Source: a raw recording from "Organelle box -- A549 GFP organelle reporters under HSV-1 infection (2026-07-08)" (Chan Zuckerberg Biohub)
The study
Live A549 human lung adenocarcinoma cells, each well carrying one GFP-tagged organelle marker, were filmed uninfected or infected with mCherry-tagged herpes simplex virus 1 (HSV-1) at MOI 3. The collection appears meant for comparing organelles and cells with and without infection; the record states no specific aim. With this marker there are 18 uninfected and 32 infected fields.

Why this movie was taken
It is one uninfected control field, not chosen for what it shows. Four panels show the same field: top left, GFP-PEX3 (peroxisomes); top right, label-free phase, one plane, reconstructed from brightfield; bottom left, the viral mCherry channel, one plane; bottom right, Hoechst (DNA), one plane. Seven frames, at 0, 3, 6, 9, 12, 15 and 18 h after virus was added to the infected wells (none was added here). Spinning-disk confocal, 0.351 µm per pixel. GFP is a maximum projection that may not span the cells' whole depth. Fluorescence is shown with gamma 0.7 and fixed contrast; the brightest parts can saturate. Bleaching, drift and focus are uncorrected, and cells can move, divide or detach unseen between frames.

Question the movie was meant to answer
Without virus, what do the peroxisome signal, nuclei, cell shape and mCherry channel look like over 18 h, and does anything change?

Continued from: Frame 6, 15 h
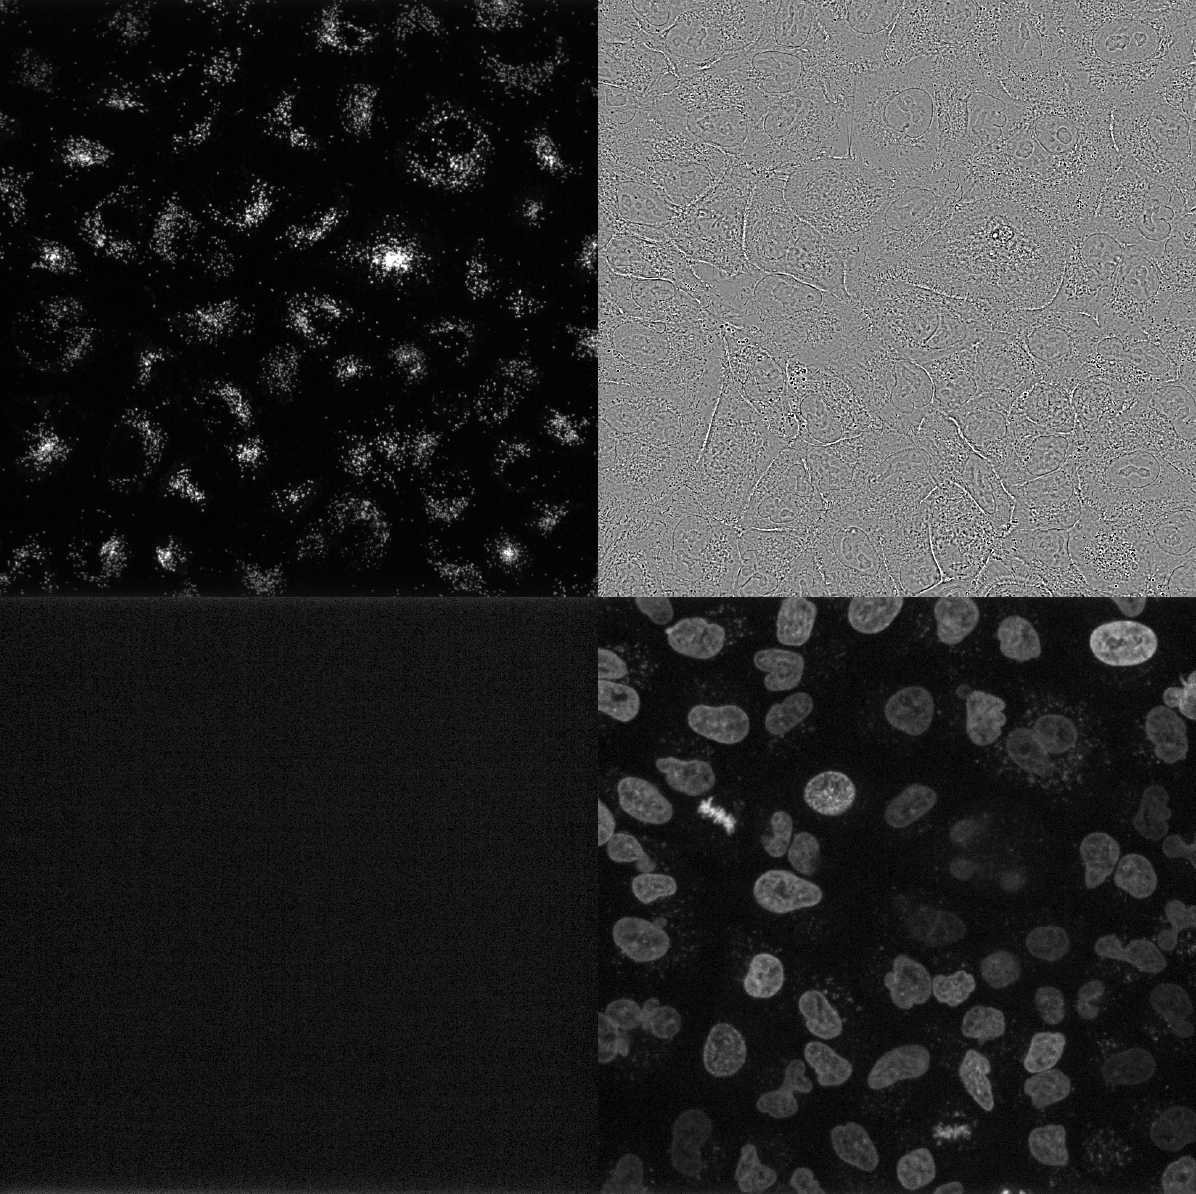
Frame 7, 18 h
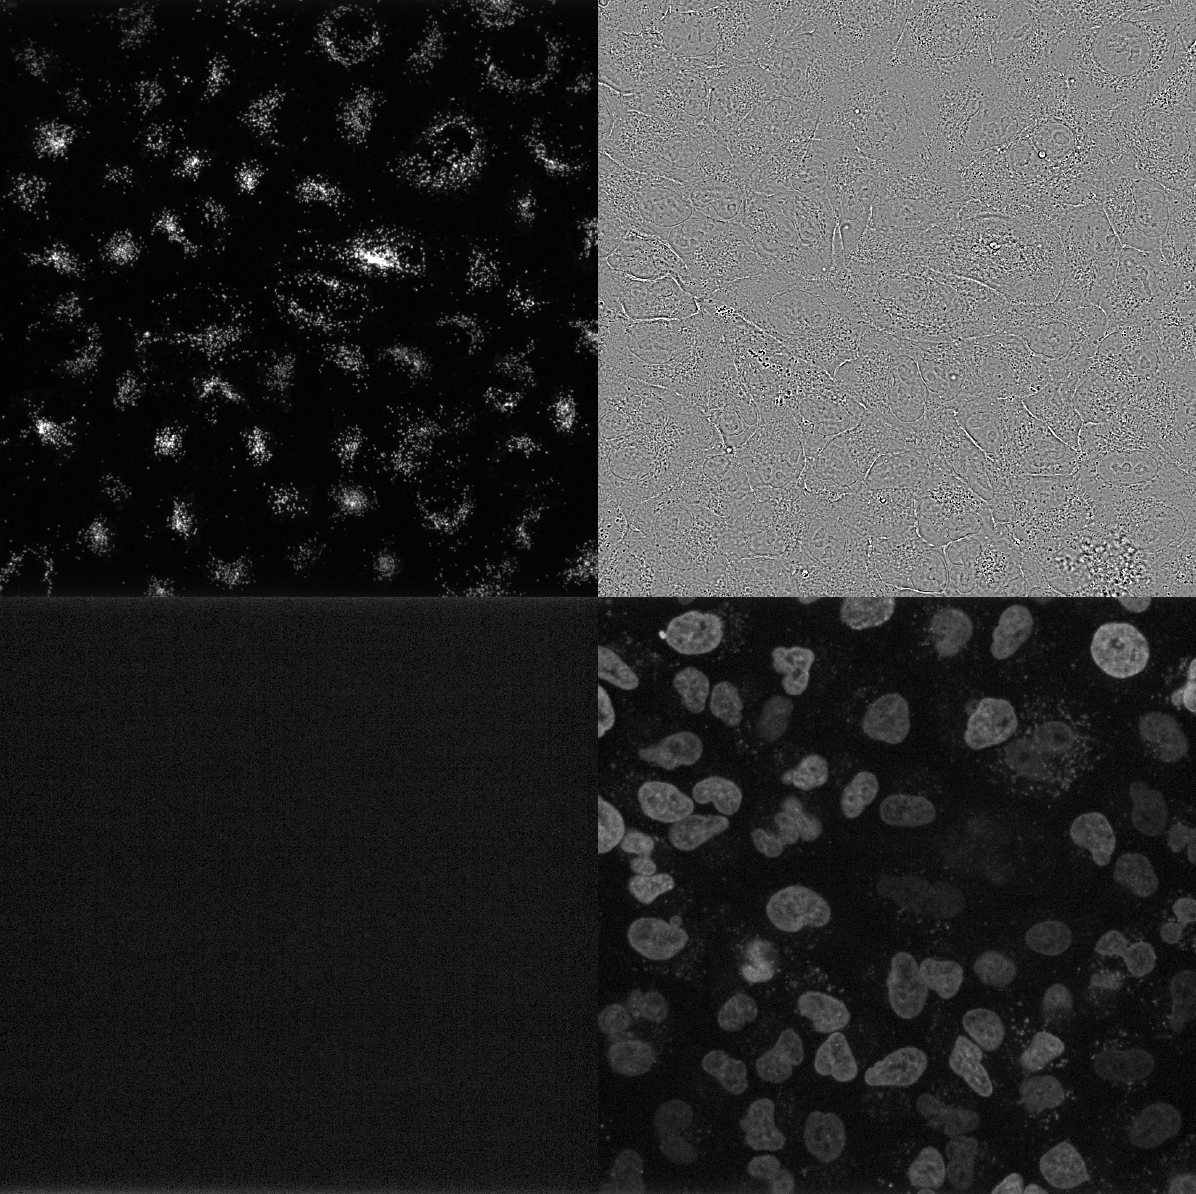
The uninfected epithelium is still renewing itself, and peroxisomes complete their division cycle. Paired interphase nuclei now lie where both 15 h metaphase plates were. The lower pair has a compact peroxisome cluster on either side, replacing the spread puncta, so both daughters inherited and regathered the organelles, probably on rebuilt microtubules. The prophase candidate has given way to two smaller nuclei with separate clusters, which supports that call, though its mitosis fell between frames.

At the lower right, a vesicle-filled cell has become coarsely blistered, and its bright peroxisome focus and the Hoechst specks among its vesicles have vanished. Death is likely, but no condensed nucleus is visible to confirm it. The multinucleated cell's focus has elongated; its nuclei are too far out of focus to judge.

No clear gap remains. Over 18 h without virus, cells migrated, divided and probably died in at least one case; peroxisomes stayed punctate, rearranging with cell state, irregular nuclei persisted, and mCherry remained background. Hoechst staining did drift: typical nuclei are about a third dimmer than at 0 h, through dye sharing among more nuclei, bleaching or focus, while cytoplasmic specks have increased about fourfold. Dimmer nuclei therefore need not mean viral damage.

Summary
These A549 cells show how peroxisome arrangement follows cell state without virus. GFP-PEX3 marks the peroxisomal membrane. In interphase, most cells hold separate puncta gathered beside the nucleus, probably by microtubules converging near the centrosome. From 0 to 6 h the cells spread and migrate into bare substrate. Net closure of the last opening almost stalls between 9 and 12 h, the gap is almost sealed by 15 h, and it is no longer clear at 18 h.

Proliferation adds to the sheet, which ends with more, often smaller, nuclei. Anaphase at 9 h, telophase and a chromosome plate at 12 h, and two metaphase plates at 15 h are followed by paired interphase nuclei; a probable mitotic cell is already present at 0 h. Peroxisomes spread through mitotic cells and cluster again afterward, so both daughters receive some. This probably reflects microtubules reorganising into a spindle and back, though neither they nor the centrosome is labelled; in HEK293 and HeLa cells peroxisomes instead gather at spindle poles (PMC2633614). At least one cell probably dies, coarsely blistered at 18 h. A blistered cell at the right edge at 3 h could be dying or leaving mitosis.

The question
The movie answers the question clearly for this field, but cannot show how typical it is. Peroxisomes stay punctate in all seven frames, while their layout changes with division (9, 12 and 15 h, with regathering at 18 h) and in individual interphase cells. Nuclei are mostly in interphase; lobed and budded forms are present from 0 to 18 h, so those shapes do not imply infection. Typical nuclei lose about a third of their Hoechst brightness and cytoplasmic Hoechst specks increase about fourfold; another uninfected field of this well changes the same way, so neither drift needs virus. Cell shape changes substantially, from spread cells bordering a gap to a crowded, continuous sheet. mCherry stays at background throughout, whereas an infected field (well C4) rises clearly above it from 9 h. Average GFP over the field is steady, but peroxisome number and GFP loss per cell cannot be judged, because cells overlap, bleaching is uncorrected and the projection may miss depth.

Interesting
1. A cell with two touching nuclei, toward the upper right, persists without visible division. Its peroxisomes go from a bright cluster beside the nuclei (0–9 h) to a broad ring around them (15–18 h), while cytoplasmic Hoechst specks accumulate. Specks increase across the whole field, so they are weak evidence of anything special here; cell-cycle arrest with lysosomal dye build-up is only a guess. The peroxisome change is clear; a lysosome marker, p21 staining and dye-free controls would test its cause.

2. The central multinucleated cell keeps one dominant peroxisome focus, perhaps around clustered centrosomes. The focus is certain, while shared cytoplasm is likely. Just below it, two nuclei that lay apart at 6 h are pressed together from 9 to 15 h, possibly a new binucleate cell after failed cytokinesis. Membrane, centrin and tubulin labels, then nocodazole, would test this.

3. At the lower right, peroxisomes of a vesicle-filled cell tighten from 9 to 15 h: the central 3 µm radius holds about 20%, then 50%, of the GFP within 10 µm. Hoechst specks lie among the vesicles and no nucleus is resolved there. The focus is lost when the cell blisters by 18 h. Peroxisomes may collapse before death. Confidence is low, since identity across frames is inferred. Minute-scale imaging with caspase and membrane-integrity dyes would test it.

